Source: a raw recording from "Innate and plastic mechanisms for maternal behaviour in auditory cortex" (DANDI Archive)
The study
Pups away from the nest emit ultrasonic distress calls, and virgin female mice can learn to retrieve them while co-housed with a mother and litter. The authors image calcium in excitatory or inhibitory auditory cortex neurons of female mice during tones, pup calls and altered calls, to ask how much call sensitivity is innate and how experience and oxytocin shape it.

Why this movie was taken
NV32 (C57BL/6), a naive virgin at the start, was co-housed, tested for retrieval every 12 h and imaged at several stages; this session is 48 h after first retrieval. Pitch-shifted versions of one pup call were played; the session name suggests call 71b shifted by 3, 6 and 9 semitones (our reading). Sound times are not stored. In vivo two-photon imaging of excitatory neurons; grey brightness is a calcium indicator (type not recorded), brighter as calcium rises with firing. One panel, scale not recorded. About 3.9 frames per s; 59 s excerpt from raw frames 71-304 of 980. A 3-frame running mean (0.8 s) and slight spatial smoothing blur fast events; motion and bleaching are uncorrected; contrast is fixed.

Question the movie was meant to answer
Do excitatory neurons in this field change brightness during the session, which ones, when, and for how long?

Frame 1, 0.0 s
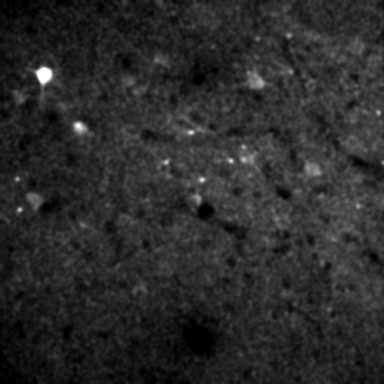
This is a patch of auditory cortex in a living female mouse, where excitatory neurons sit in a dense felt of dendrites and axons threaded by blood vessels. When such a neuron fires, voltage-gated channels let calcium in, the indicator binds it and brightens, then dims over roughly a second or more as pumps and buffers clear it. The experiment asks which neurons respond to a pup call shifted in pitch, in a virgin female imaged 48 h after she first retrieved pups; since sound times are missing, brightening alone cannot be tied to a call.

At this moment most of the population appears quiet: the neuropil glows weakly, and only a few somata stand out. One neuron is bright enough to saturate, with thin processes, probably dendrites, leaving its cell body; a smaller neighbour is moderately bright, and several others are faint. Either of the bright pair could be firing, or could simply hold more indicator or have high resting calcium; only change over time can tell. The small bright points are probably dendrites or axonal swellings cut in cross-section, though some could be autofluorescent granules. Dark round and elongated gaps are probably vessels, which exclude indicator, and some unlabelled cell bodies.

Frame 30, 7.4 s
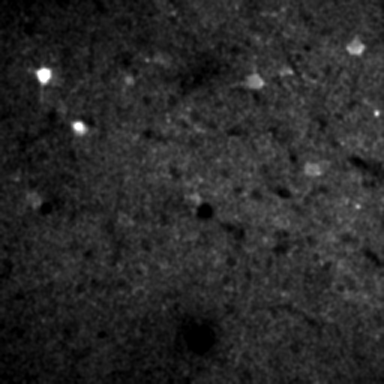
Individual excitatory neurons fire in separate episodes, and one of these coincides with a field-wide rise in the neuropil. Near the centre a crescent-shaped soma, invisible before, climbs at about 2.7 s, peaks at 3.1 s and fades by about 5 s. The neuropil brightens modestly with it, peaking near 3.5 s, while the pyramidal-shaped soma stays steady, so many axons and dendrites were probably active together; neuropil signal in cortex reflects such aggregate activity [PMC5519560].

The smaller neighbour of the saturated cell settles the earlier doubt: its calcium falls over about 3.5 s, as if clearing after earlier firing, stays low to 4.9 s, then more than doubles to a peak at 6.1-6.4 s and starts to fall, so it probably fired a fresh burst. The saturated cell fires too: its clipped area shrinks to about a third by 3.6 s, then more than triples at 4.6 s as its processes show again. A neuron near the upper right appears at 4.9 s as a ring, its nucleus darker because many indicators are kept out of it, peaks at 6.1 s and is already dimming. Two faint somata lower in the field also brighten around 6.1 s and fade. This overlap could reflect a shared sound or chance.

A point beside the round vessel flashes near 2 s with a short segment in line with it, probably one dendrite. Most of the central points seen at the start vanish within 1-3 s, so they were probably brief calcium events, not autofluorescent granules.

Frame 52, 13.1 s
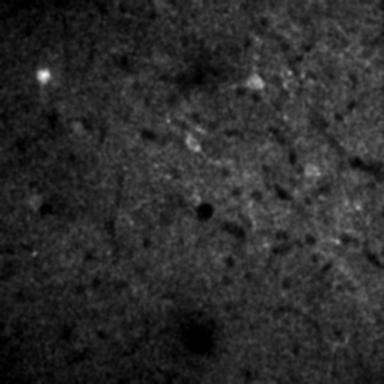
Calcium is now being cleared from the neurons that fired earlier, while different cells take a turn. The smaller neighbour of the saturated cell fades steadily from 7.4 s and is barely visible by 12.0 s, a slow decline that fits pumps and buffers removing calcium after a burst ends, perhaps prolonged by indicator kinetics or a few trailing spikes. The upper-right neuron follows a similar course, dimming to a faint ring by 10.2 s and then merging into the neuropil. The saturated cell also drops, most clearly by 13.1 s, and its process fades, so its brightness was partly elevated calcium and not only heavy indicator loading.

Meanwhile some cells fire twice in quick succession. A ring-shaped soma below centre peaks faintly at 9.0 s and more strongly at 11.8 s, and is gone by 13.1 s. A small ring cell at the lower left does the same at 8.2 and 10.0 s. Each event lasts about a second, which suggests only a few spikes.

At 13.1 s the central crescent cell lights up again, about 10.2 s after its first rise, and the neuropil is climbing with it. This could be a second response to a shared input, perhaps a repeated sound; two events cannot yet exclude chance. The pyramidal-shaped soma shows no clear event.

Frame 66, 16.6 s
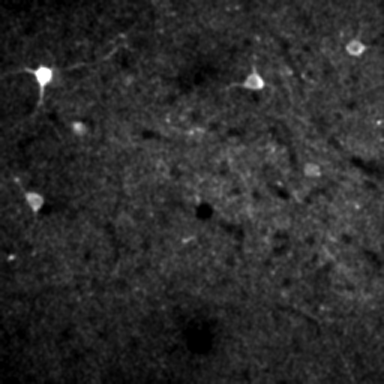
A scattered group of excitatory neurons now fires almost together, after about 2 s in which calcium was mostly being cleared. First the central crescent cell peaks at 13.3 s, and the neuropil surges across the whole field to a peak near 13.8 s. A branched, dendrite-like process to the right of the round vessel flashes with them and is nearly gone by 15.4 s, as the crescent soma has faded by 14.8 s. One cell, the neuropil and a separate process rising together point to a broad input rather than isolated firing.

By 16.1 s calcium climbs in the formerly saturated cell, its smaller neighbour and a soma beside a vessel at the left. By 16.6 s the first saturates again and its dendrites show, probably because back-propagating spikes open calcium channels there. The upper-right ring cell also returns by 16.6 s, and one pyramidal-shaped soma brightens with its dendrites, so it does respond. Vessels and another soma to the right stay unchanged, which argues against a focus shift.

The smaller neighbour and ring cell were also active together near 6.1 s, and both times about 3 s after the crescent cell. Shared input, perhaps a repeated sequence of sounds, is therefore more plausible than the staggered events suggested; spontaneous co-activity remains possible.

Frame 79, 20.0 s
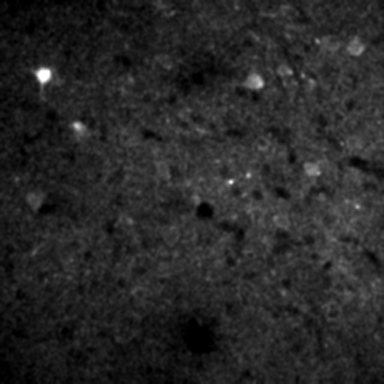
The neurons that fired together are now clearing calcium at different rates, and a second, weaker round begins within about 3 s. The vessel-side soma at the left drops fastest, down to a faint outline by 18.4 s, which suggests a short burst. The pyramidal-shaped cell dims more slowly as its dendrites fade. The saturated cell also loses its dendritic signal, probably because thin processes, with more membrane for their volume, clear calcium quickly; its clipped soma hides any fall there.

The smaller neighbour and the upper-right ring cell dim together to 18.4 s, then rise again by 19.5 s, their third shared episode, while the left soma stays low. This strengthens the case for shared input, though not necessarily sound. Two central points light up between 18.4 and 19.5 s, probably dendrites or axonal swellings. Faint somata also appear near the ring cell, but that cell's nucleus now looks filled in, so slight axial movement may contribute.

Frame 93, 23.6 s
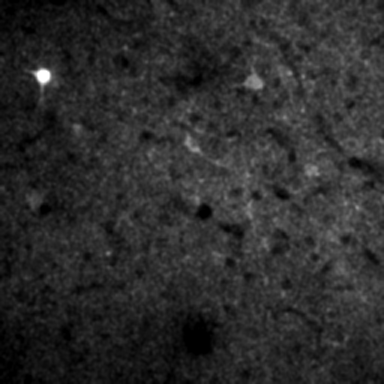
Calcium is being cleared from the pair that fired together, and by the end of the interval the central crescent cell is filling for a third time. The smaller neighbour of the saturated cell fades over about 3.5 s to a faint trace, while the upper-right ring cell is lost in the neuropil by about 22.3 s. Their joint decline fits a shared episode ending. The two central points are gone by 21.2 s, so they were probably brief dendritic or axonal events.

The saturated cell then swells in brightness at 23.0 s and its dendrites reappear, probably a new burst, but this time neither partner joins, so its input is not always shared with them.

By 23.6 s the crescent cell, above the round vessel, has returned with a long thin process, probably a dendrite. The branched process to the right of the vessel reappears as well, and the neuropil is rising again. The cell's three rises begin 10.2 and 10.6 s apart, close to a regular beat, and a repeated sound would explain that better than chance. A small displacement of the field at 23 s may change how sharp vessels and dendrites look, but the recurrence is hard to attribute to it.

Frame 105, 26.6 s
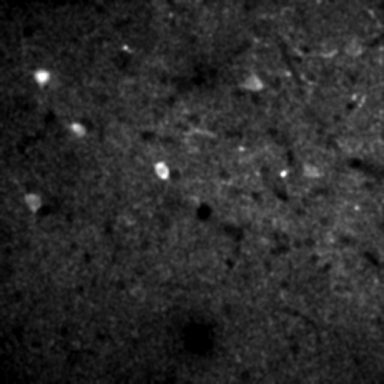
A previously silent excitatory neuron left of centre fires strongly, the clearest single-cell response so far. It is invisible until 24.6 s, appears as a ring at 25.1 s, saturates by 25.6 s and begins dimming by 26.6 s. A rise within about 1 s suggests a burst of spikes, and its darker nucleus fits an indicator confined mostly to cytoplasm. The nearby vessels stay in place, so focus drift alone is unlikely.

It fires just as the third crescent-cell event runs down. The crescent cell and the neuropil peak together around 24.1-24.3 s, then the cell thins to a ring and is lost by 26.6 s. At about 3 s this is its longest event so far, so it probably fired more spikes or received a longer input. The neuron left of centre had no part in the two earlier events, so if the same input returns, it recruits different cells each time; in other auditory cortex recordings, repeats of one sound also activate differing ensembles [PMC12685297].

The originally saturated cell dims and loses its dendrites, as its burst ends. By 26.6 s its smaller neighbour jumps in brightness while the left vessel-side soma rises more gradually, this time without it, so their shared input appears flexible. A bright point with a short tail near the top lasts about 2.5 s, probably a dendritic or axonal event.

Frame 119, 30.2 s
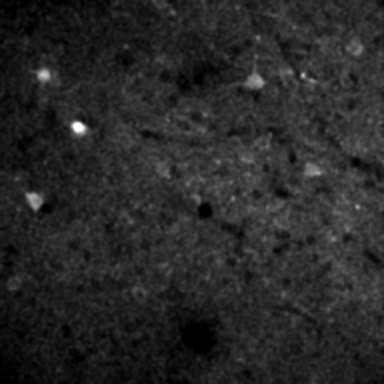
Two neurons now show contrasting calcium time courses. The neuron left of centre dims steadily, most quickly up to 27.9 s, and is barely visible by 30.2 s. This smooth decline suggests one burst followed by clearance, with little further firing. The smaller neighbour keeps climbing and saturates by about 27.9 s. Its core stays clipped to 30.2 s, but the clipped area is largest near 28.2 s and shrinks by about a third, so its calcium is already falling slowly after a longer or stronger train.

The vessel-side soma at the left rises more slowly, to a broad peak near 28.9-29.7 s, while the originally saturated cell dims throughout. The former partners are therefore out of step, further weakening the idea of a fixed shared input. A faint ring cell lower in the field brightens for about a second around 28.4 s, probably a few spikes. A thin process beside the smaller neighbour brightens briefly around 27.9 s, probably a dendrite or axon, but whose is unclear. By 30.2 s the pyramidal-shaped cell's upward dendrite appears with little somatic brightening; as nearby vessel outlines also change, slight axial movement is as likely as calcium entry.

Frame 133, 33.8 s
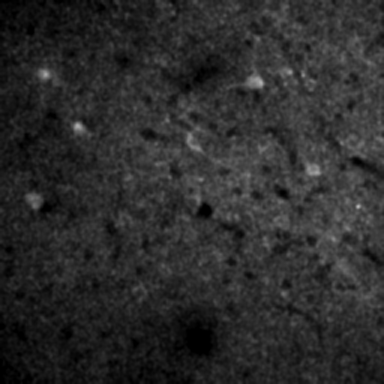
Calcium is being cleared from all three active neurons at the left, with no sign of a fresh burst, so this cluster is returning toward rest. The smaller neighbour of the originally saturated cell is still clipped at 30.7 s, then falls to moderate brightness by 33.8 s. Its strong train has therefore ended or slowed greatly, and pumps and buffers are removing the load. The vessel-side soma dims sooner, mostly by about 31.5 s, while the originally saturated cell declines more gently. The upper-right ring cell also fades into the neuropil.

As this cluster quietens, the central crescent cell fires for the fourth time. It is hinted at 33.3 s and clear at 33.8 s with its thin process, and the neuropil brightens with it. This rise begins about 10.0 s after the previous one, so the four are spaced 10.0-10.6 s apart, a regularity that spontaneous firing would rarely produce and a repeating sound would. The long vessel beside the cell looks broken into segments, so the depth of view may have moved slightly, but the field as a whole is well aligned here and somata such as the pyramidal-shaped cell keep their brightness, so firing is the better explanation.

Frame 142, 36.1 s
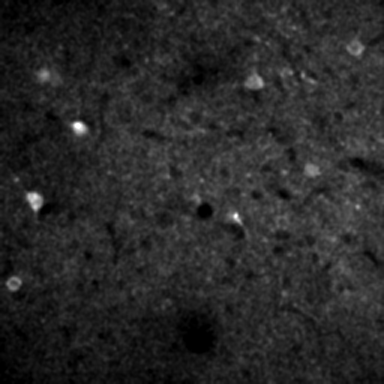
Several excitatory neurons fire in quick succession, right behind the crescent cell and the neuropil, which peak at 34.0-34.3 s. The vessel-side soma at the left follows: its calcium jumps between 33.8 and 34.3 s, peaks around 34.6-34.8 s, and fills processes at opposite ends of the cell, much faster than its earlier slow rise. A strong burst with spikes back-propagating into its dendrites probably explains this. By 36.1 s those dendrites are fading, while the soma stays bright.

The upper-right ring cell returns almost with it, at 34.3-34.8 s. The smaller neighbour of the original bright pair waits until about 35.3 s and then saturates, while its partner keeps dimming. The ring-shaped neuron at the lower left, last active near 8 and 10 s, reappears at 35.8 s. This stagger could reflect successive sounds, differing latencies to one input or spontaneous firing.

Beside the round vessel, a bright point with a tail lights up from 34.3 s, in line with a briefer segment farther along, probably parts of one dendrite; the same pair flashed near 2 s. The central crescent is gone by 35.3 s, after about 1.8 s, as in its first event, so ordinary clearance is enough to explain its loss.

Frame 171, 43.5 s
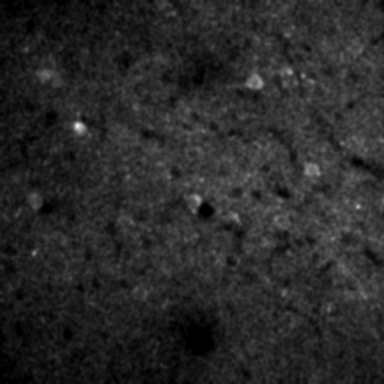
The neurons that fired around 35 s spend most of this interval clearing calcium, and then one fires again on its own. The lower-left ring cell peaks at 36.4 s, has lost about half its signal by 37.4 s and is lost by 38.7 s, which fits a short burst. The vessel-side soma fades steadily over the whole 7 s to a faint outline, with no sign of refiring; its larger load, and perhaps some trailing spikes, probably stretch the decline. The upper-right ring cell does refire: it climbs to a second, higher peak at 36.6-36.9 s, fades by about 39 s and rises slightly once more near 41 s. The tailed dendritic point largely disappears by 38.7 s.

The bright-pair cell nearer the vessel-side soma falls to a low level by 39.9-41.0 s, saturates again by 42.2 s and is dimming by 43.5 s. Neither its original partner, the vessel-side soma nor the ring cell clearly joins it, so this burst probably reflects spontaneous firing or an input the others did not answer.

The soma beside the round vessel brightens modestly from about 40 s to 43.5 s, but vessel outlines at the right also change, so a slight depth shift may contribute.

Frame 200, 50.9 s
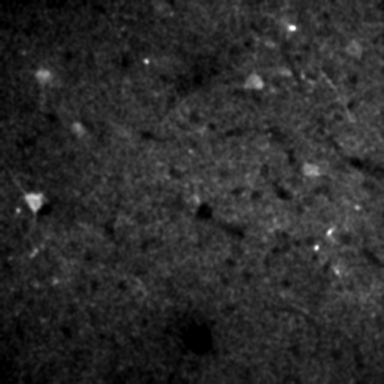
The excitatory neurons keep firing in turn, beginning with the fifth event of the central crescent cell and ending with a strong burst in the vessel-side soma at the left. The crescent cell rises at about 43.8 s, 10.4 s after its previous rise, peaks with its thin process at 44.8 s as the neuropil peaks too, thins to a ring by 46.1 s and is then lost. The branched process to the right of the round vessel lights up again with it. Such regular returns make real, input-driven firing far more likely than depth shifts.

The vessel-side soma follows within about 0.5 s, roughly doubling to a brief peak at 45.3 s, and sinks to a faint outline by 49.7 s. It also fired just after the crescent cell near 34 s. By 50.9 s its calcium has jumped once more and processes show at opposite ends, so back-propagating spikes again probably load its dendrites.

The originally saturated cell peaks near 46.6-47.1 s with its dendrite visible, then clears slowly, while its smaller neighbour fades until 49.7 s and recovers slightly by 50.9 s. Bright points near the top from about 48.7 s and a cluster at the right by 50.7 s are probably dendritic or axonal calcium events.

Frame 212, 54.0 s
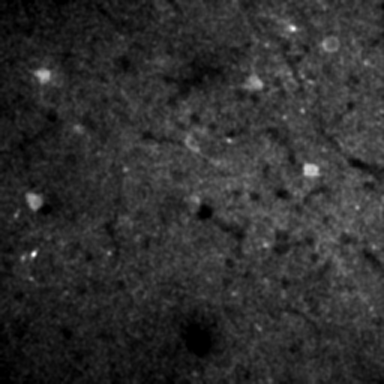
Excitatory neurons fire one after another here, opening with a trio at the left. The vessel-side soma and both cells of the original bright pair rise together and peak around 51.5-51.7 s, then dim, as the vessel-side cell loses its processes. The same three rose together near 16 s, so they probably share an input at times, though they often fire apart.

A ring-shaped neuron then emerges in the upper right at 51.5 s, saturates by 52.0 s and is a faint ring by 54.0 s, a brief rise and slower fall suggesting a short burst. It lies beside the ring cell seen earlier, which stays faint, and had shown itself only weakly near 19.5 s, so neighbouring neurons here are driven separately.

The soma at the right, unchanged at 16.6 s, proves responsive: it jumps by 53.0 s and peaks at 53.2-53.5 s, while the nearby pyramidal-shaped cell barely changes, which argues against a focus shift.

The central crescent and its process return at 54.0 s for the sixth time, on the same beat of about 10.3 s as before. A recurring sound could produce that spacing; chance or axial movement would hardly keep it. The cluster of points at the right fades by about 52 s, consistent with brief dendritic or axonal events.

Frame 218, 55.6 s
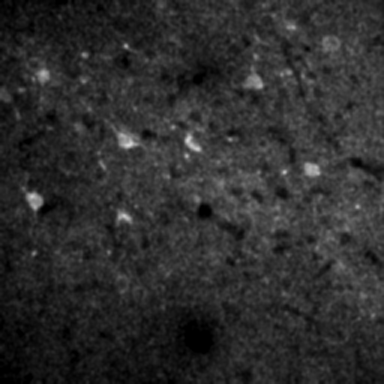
A fresh wave of firing passes through the centre of the field, with different excitatory neurons joining over about 1.5 s. The central crescent cell leads: its calcium climbs from a faint ring at 54.0 s to saturation by 54.5-54.8 s, its strongest event, and its long process fills too, probably a dendrite loaded by back-propagating spikes. The neuropil surges across the whole field at the same time, also to its highest level so far, and the branched process right of the round vessel lights up again. The cell's six rises are spaced 10.0-10.6 s apart, regular to within about one frame, so an external rhythm such as a repeated sound is now the most likely driver, although sound times are needed to prove it. By 55.6 s the process has almost cleared while the soma is still dimming.

A neuron to its left brightens from 54.8 s with dendrites at both ends, a ring cell lower down flares briefly around 55.0 s, and another soma between them rises until 55.6 s, when the vessel-side soma also brightens. Most of these recruits were silent in the earlier events, so the same drive probably reaches different cells each time; spontaneous activity could add to it. From 55.0 s the pyramidal-shaped cell's upward dendrite and nearby vessels sharpen, so slight axial movement may enhance the later recruits.

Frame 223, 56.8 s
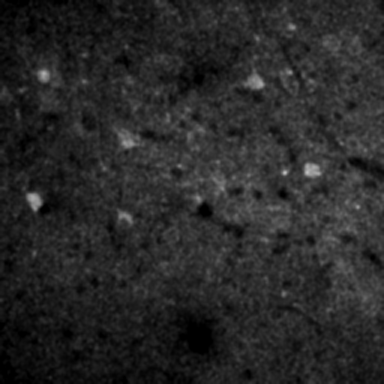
The wave of firing through the centre is ending, and its recruits clear calcium at different rates. The crescent cell, first to fire, is nearly gone by 56.3 s and leaves only a trace, about 2 s after it rose, much as in its earlier events. The neuron to its left dims more gradually and still shows its outline at 56.8 s. The soma below that one shrinks to a faint arch, most quickly between 55.8 and 56.1 s. Different spike numbers or calcium buffering could explain the spread.

The vessel-side soma at the left joins last: it peaks around 56.1 s with its processes lit, then starts to dim as they fade, consistent with another short burst. It also peaked within about 1 s of the crescent cell near 34 and 45 s, so it may follow the same recurring input. A point beside the soma at the right appears at 55.6 s, is brightest from 55.8 to 56.3 s and is still fading at 56.8 s while that soma stays steady, so it is probably local calcium in a dendrite or an axonal swelling.

The pyramidal-shaped cell loses its upward dendrite and briefly shows a sideways one, without clear somatic brightening; slight axial movement probably contributes.

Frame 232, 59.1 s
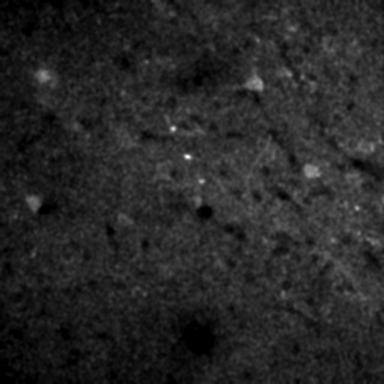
The somata that joined the last wave finish clearing calcium, while activity shows up in small structures near the centre. The neuron left of centre and the arch-shaped soma below it sink to faint traces by about 57.9 s, and the vessel-side soma at the left dims more slowly. The pyramidal-shaped cell stays nearly steady, so a focus shift is unlikely to explain all of this.

Three points in a rough line above the round vessel then light up. The lowest appears at 57.3 s, where a point was also bright at the start, and weakens by 58.4 s, just as the upper two emerge, strengthening to 58.9 s with no new soma firing nearby. They are probably axonal swellings or dendrites in cross-section. A spike crosses such distances in milliseconds, so the delay of up to 1 s argues against a single spike in one shared process. However, the whole field shifts slightly at 58.1-58.4 s, exactly as the upper two appear, so tissue movement may have carried them into view.

Over this excerpt, excitatory neurons clearly change individually, mostly for 1-5 s. One of them, the crescent cell, fires together with the neuropil every 10.3 s or so, the strongest sign of a repeated sound, but without sound times call sensitivity remains unresolved.

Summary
Excitatory neurons let calcium in as they spike, the indicator brightens, and pumps and buffers then clear the load. Here that cycle ran mostly cell by cell, but one rhythm stands out. The central crescent cell fired six times, rising at about 2.7, 12.9, 23.4, 33.4, 43.8 and 54.1 s, and the neuropil across the whole field brightened with it each time. Other cells were less regular. The bright cell at upper left was saturated at 0 and 20 s and much dimmer later. Its smaller neighbour and the upper-right ring cell rose together near 6, 16 and 19.5 s, then often separately. A scattered group rose almost together at 16.1-16.6 s. A silent neuron left of centre fired at 25.1-25.6 s and cleared by 30 s, while the smaller neighbour saturated for about 3-4 s. The vessel-side soma burst near 34, 45, 51 and 56 s, with processes lit in the stronger bursts, probably by back-propagating spikes. A second ring cell, beside the earlier one, fired at 52 s. The crescent cell's last event opened a wave through the centre at 54-56 s. By 59.1 s most somata had cleared and three small points were active.

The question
Partly. Individual excitatory neurons clearly change brightness, mostly for 1-5 s, with some declines lasting longer. The crescent cell is the best candidate for a sound response: its six events last about 2-3 s and are spaced 10.0-10.6 s apart, regular to within about a frame, and neuropil and a nearby process join in. Depth shifts do not explain this, since steady somata keep their brightness and neuropil does not follow field movement. A repeating sound or sequence is the likeliest driver, but this is inferred; five other recordings from the study showed no comparable 10 s neuropil rhythm. Other clear responders are the neuron left of centre (25-30 s) and the vessel-side soma (faint at 20.0 s, bright with processes at 50.9 s). The pyramidal-shaped cell and the soma at the right mostly stay steady, with one clear event each, near 17 and 53 s. Saturation hides peaks in the brightest cells, and slight axial movement may shape weaker events. Without sound times, the excerpt cannot show which call was answered, whether pitch matters, or whether maternal experience changed anything.

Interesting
1. The crescent cell and neuropil share a beat of about 10.3 s, while the neurons that join differ from cycle to cycle. A repeated input may recruit a changing ensemble, as reported for auditory cortex elsewhere [PMC12685297]. Fairly sure of the rhythm, less of its cause; aligning the full recording, about 24 cycles long, to the sound log would test it.

2. The vessel-side soma rises slowly over seconds (26-30 s) but at other times jumps within about 1 s with processes lit (34, 51 s), and its peaks at 34.8, 45.3 and 56.1 s each follow the crescent cell by 0.5-1.3 s. It may switch between sparse firing and input-driven bursts. Moderately sure; cell-attached recording during imaging would test it.

3. The initially saturated cell is much dimmer at 33.8, 50.9 and 59.1 s, with partial recoveries near 47 and 52 s, while the pyramidal-shaped cell holds steady. Uniform bleaching fits poorly, so its firing may have fallen through adaptation or a changed network state. Fairly unsure, because depth drift could contribute; motion-corrected volumetric imaging at lower gain, with pupil tracking, would test it.

